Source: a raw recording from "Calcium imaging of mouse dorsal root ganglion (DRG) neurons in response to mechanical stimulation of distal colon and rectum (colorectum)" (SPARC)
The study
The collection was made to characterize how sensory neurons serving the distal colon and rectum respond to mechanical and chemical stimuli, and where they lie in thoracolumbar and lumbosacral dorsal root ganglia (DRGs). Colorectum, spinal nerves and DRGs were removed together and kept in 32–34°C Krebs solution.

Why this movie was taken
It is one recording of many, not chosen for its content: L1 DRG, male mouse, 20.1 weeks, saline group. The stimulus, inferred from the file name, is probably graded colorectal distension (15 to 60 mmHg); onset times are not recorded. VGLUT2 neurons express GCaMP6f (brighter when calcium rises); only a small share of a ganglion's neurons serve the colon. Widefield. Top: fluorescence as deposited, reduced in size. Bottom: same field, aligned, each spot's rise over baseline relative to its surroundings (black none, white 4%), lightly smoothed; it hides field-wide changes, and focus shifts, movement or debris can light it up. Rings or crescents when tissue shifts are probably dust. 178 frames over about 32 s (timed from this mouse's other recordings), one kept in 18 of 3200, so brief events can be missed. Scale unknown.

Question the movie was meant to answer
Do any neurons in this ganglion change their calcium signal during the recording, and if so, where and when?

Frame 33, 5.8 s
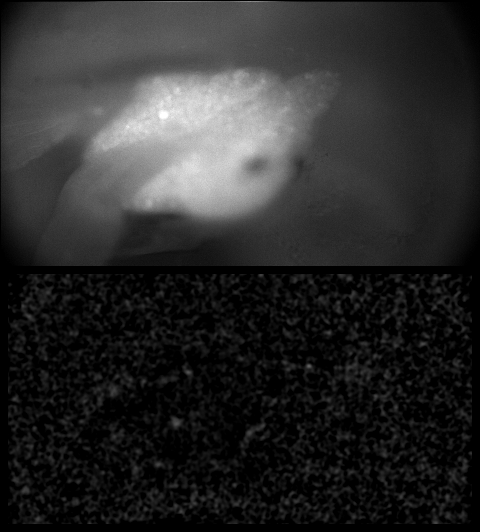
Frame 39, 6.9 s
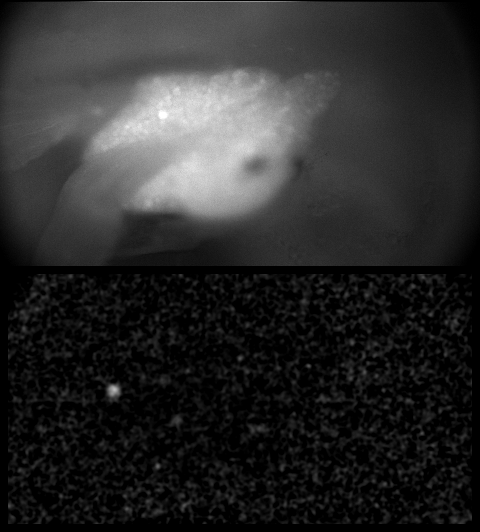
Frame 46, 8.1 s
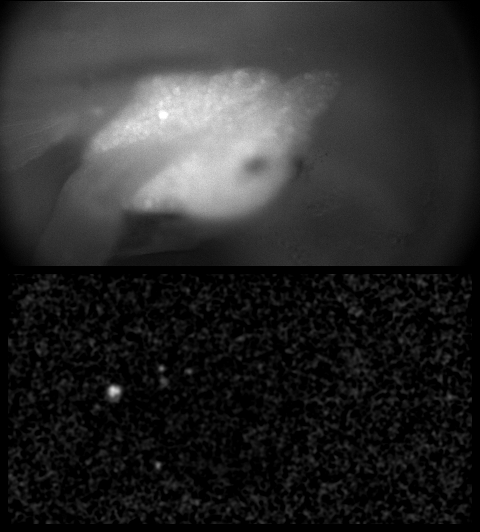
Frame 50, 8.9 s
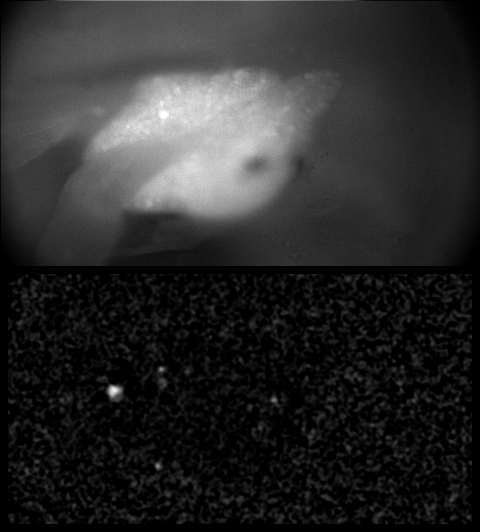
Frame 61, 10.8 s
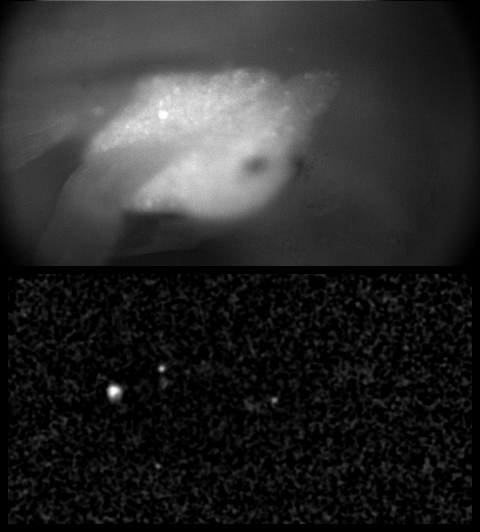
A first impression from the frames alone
One soma climbs for about five seconds, plateaus and recovers slowly, unlike the other active cells. The frames show a faint start near 5.2 s, a steep climb by 6.3 s, a creeping rise to about 10.8 s, a plateau to about 15 s, and a trace until about 21 s. The tapering-end neuron halves in little more than a second. Single-spike GCaMP6f transients in such ganglia are reported to recover in one to two seconds (PMC6513768), so one brief spike burst is a poor fit. Inference: a slowly adapting afferent, sustained ectopic firing, or a large load slowly returned by mitochondria. The slow acceleration of decay after 15 s (shallow, then steeper, then a long tail) is informative, because spiking that thins out and passive buffering predict different curve shapes.

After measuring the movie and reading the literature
One sensory neuron stays bright for ten seconds
One sensory neuron in a mouse ganglion really does brighten within a few seconds, stay bright to about 15 s and fade by about 21 s, most simply because it fired for about ten seconds, but whether its slow fade is dwindling firing or slow calcium removal cannot be told from this movie.

Sensory neurons of the gut have their cell bodies in ganglia beside the spine, and GCaMP6f brightens when those cells fire. The first reader saw one cell body in an L1 ganglion rise, hold and recover slowly, and asked whether it was unusual.

What cannot be tested comes first. There is no voltage record, no stimulus timing, no drug block and no second distension at this focal plane, so cause and mechanism are inferred from one event in one cell.

The event is real. In the deposited fluorescence, with surrounding tissue subtracted, the spot leaves baseline at 5.1 s, jumps at about 6 s, reaches 90% of its peak by 8.9 s, holds until 14.8 s and is gone by about 21.5 to 23 s. Its 8-15 s rise, 6.4%, compares with a spread of 0.23% at 377 sham sites. Shifts stay under half a pixel, and neither focus nor brightness follows the event. All parts of the spot share the time course. Keeping one frame in 18 could hide single spikes but could not make the plateau.

Two parts of the description need changing. The fall is close to a straight line, without the long tail of an exponential. And the cell is longest in its own movie (1 of 6 strong spots) but not alone: by the same raw measurement, 4 of 25 strong movie-spots stay above half-peak for 8 s or more, in 2 of 4 other movies of this ganglion, two of the four being cut off by the movie's end. An earlier count of mine, three of four movies, did not survive the raw traces. The cell itself was silent in all four.

The likeliest cause of the rise and plateau is ordinary: firing that continued for about ten seconds. Brief events in other cells here decay with time constants of 0.29 to 0.70 s, and a single-spike transient lasts 1.31 s in the source paper, so a nine-second hold needs continuing calcium entry unless this cell clears unusually slowly. The paper says distension usually drives firing too fast to separate spikes.

The fall is less clear. I first read it as thinning firing. Tested directly, saturable passive removal fits better than a straight ramp-down of firing (AICc -151 against -137 at best). Other firing patterns could fit too, so I call it even. Nothing points to mitochondria in particular.

Whether distension caused the firing is unknown; cells start at many different moments.

A sound observation of a familiar kind, close to PMC7991386, with no sign of new biology.

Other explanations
1. Slow saturable removal of a calcium load after firing stops near 15 s: about even for the 15-21 s limb. For: best fit of the fall; long spike trains gave a plateau in decay in other DRG neurons (PMC6709205). Against: brief events in other cells clear fast. Pumps, exchanger, indicator non-linearity and mitochondria are not separable.
2. A single burst, then slow return covering the plateau as well: about 12%. Against: the signal climbs or holds from 6 to 15 s with no early fast fall. Not excluded if storage is strong.
3. Spontaneous or ectopic rather than distension-evoked firing: about half of the firing share. For: unsynchronised onsets, and a long event in a shear movie. Untestable without stimulus times.
4. Several overlapping cells: about 10%. For: the spot is two to three times wider than three other active spots (3.4-5.3 px). Against: all sub-regions share one time course. A large or out-of-focus single cell fits as well.
5. Motion, focus, bleaching or debris: under 3%.

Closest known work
Nearest: PMC7991386 (opened, main sections). Same group, preparation, indicator and stimulus; distension responses without separable spikes. Left as new: only the time course of this one cell, with its near-linear fall, which is a detail and not a finding.
PMC6513768 (opened, Methods, Results and passages): same method at 100 frames/s in L5-S1; Fig. 3B caption shows graded-distension responses, and signal height follows firing rate at 4-8 Hz. Differs: other ganglia; no slow recovery in the text read. The 1.3-s figure is from PMC7991386; passages read here say only that GCaMP6f recovers fast.
PMC6709205 (opened, passages): GCaMP6s in parvalbumin DRG neurons; trains above 50 spikes gave a plateau in decay or a slope change in rise. Differs: slower indicator, driven spikes, other cell type.
PMC6288476 (opened, passages): review; pelvic muscular colorectal afferents adapt more slowly than splanchnic ones, which mildly counts against a slowly adapting colonic afferent in L1. Differs: electrophysiology.
PMC11017743 (opened, passages): spontaneous activity with GCaMP6s in inflamed mice. Differs: in vivo, L4, not colon.

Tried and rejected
Field motion as a stimulus clock: shifts too small, and differ between movies. Spike-sized steps on the plateau: no excess variance. Same cell at other planes: silent, uninformative off-focus. The cell's last drop as its clearance time (tau 0.9 +/- 0.16 s from 20.9 s): start point chosen after seeing the trace, not used. Linearly waning firing as sole account of the fall: beaten by saturable passive removal. lyr3_1 as a third repeat: withdrawn. Decay fits for (250,141), (161,103) and (204,114) were unusable. Searches found nothing closer.

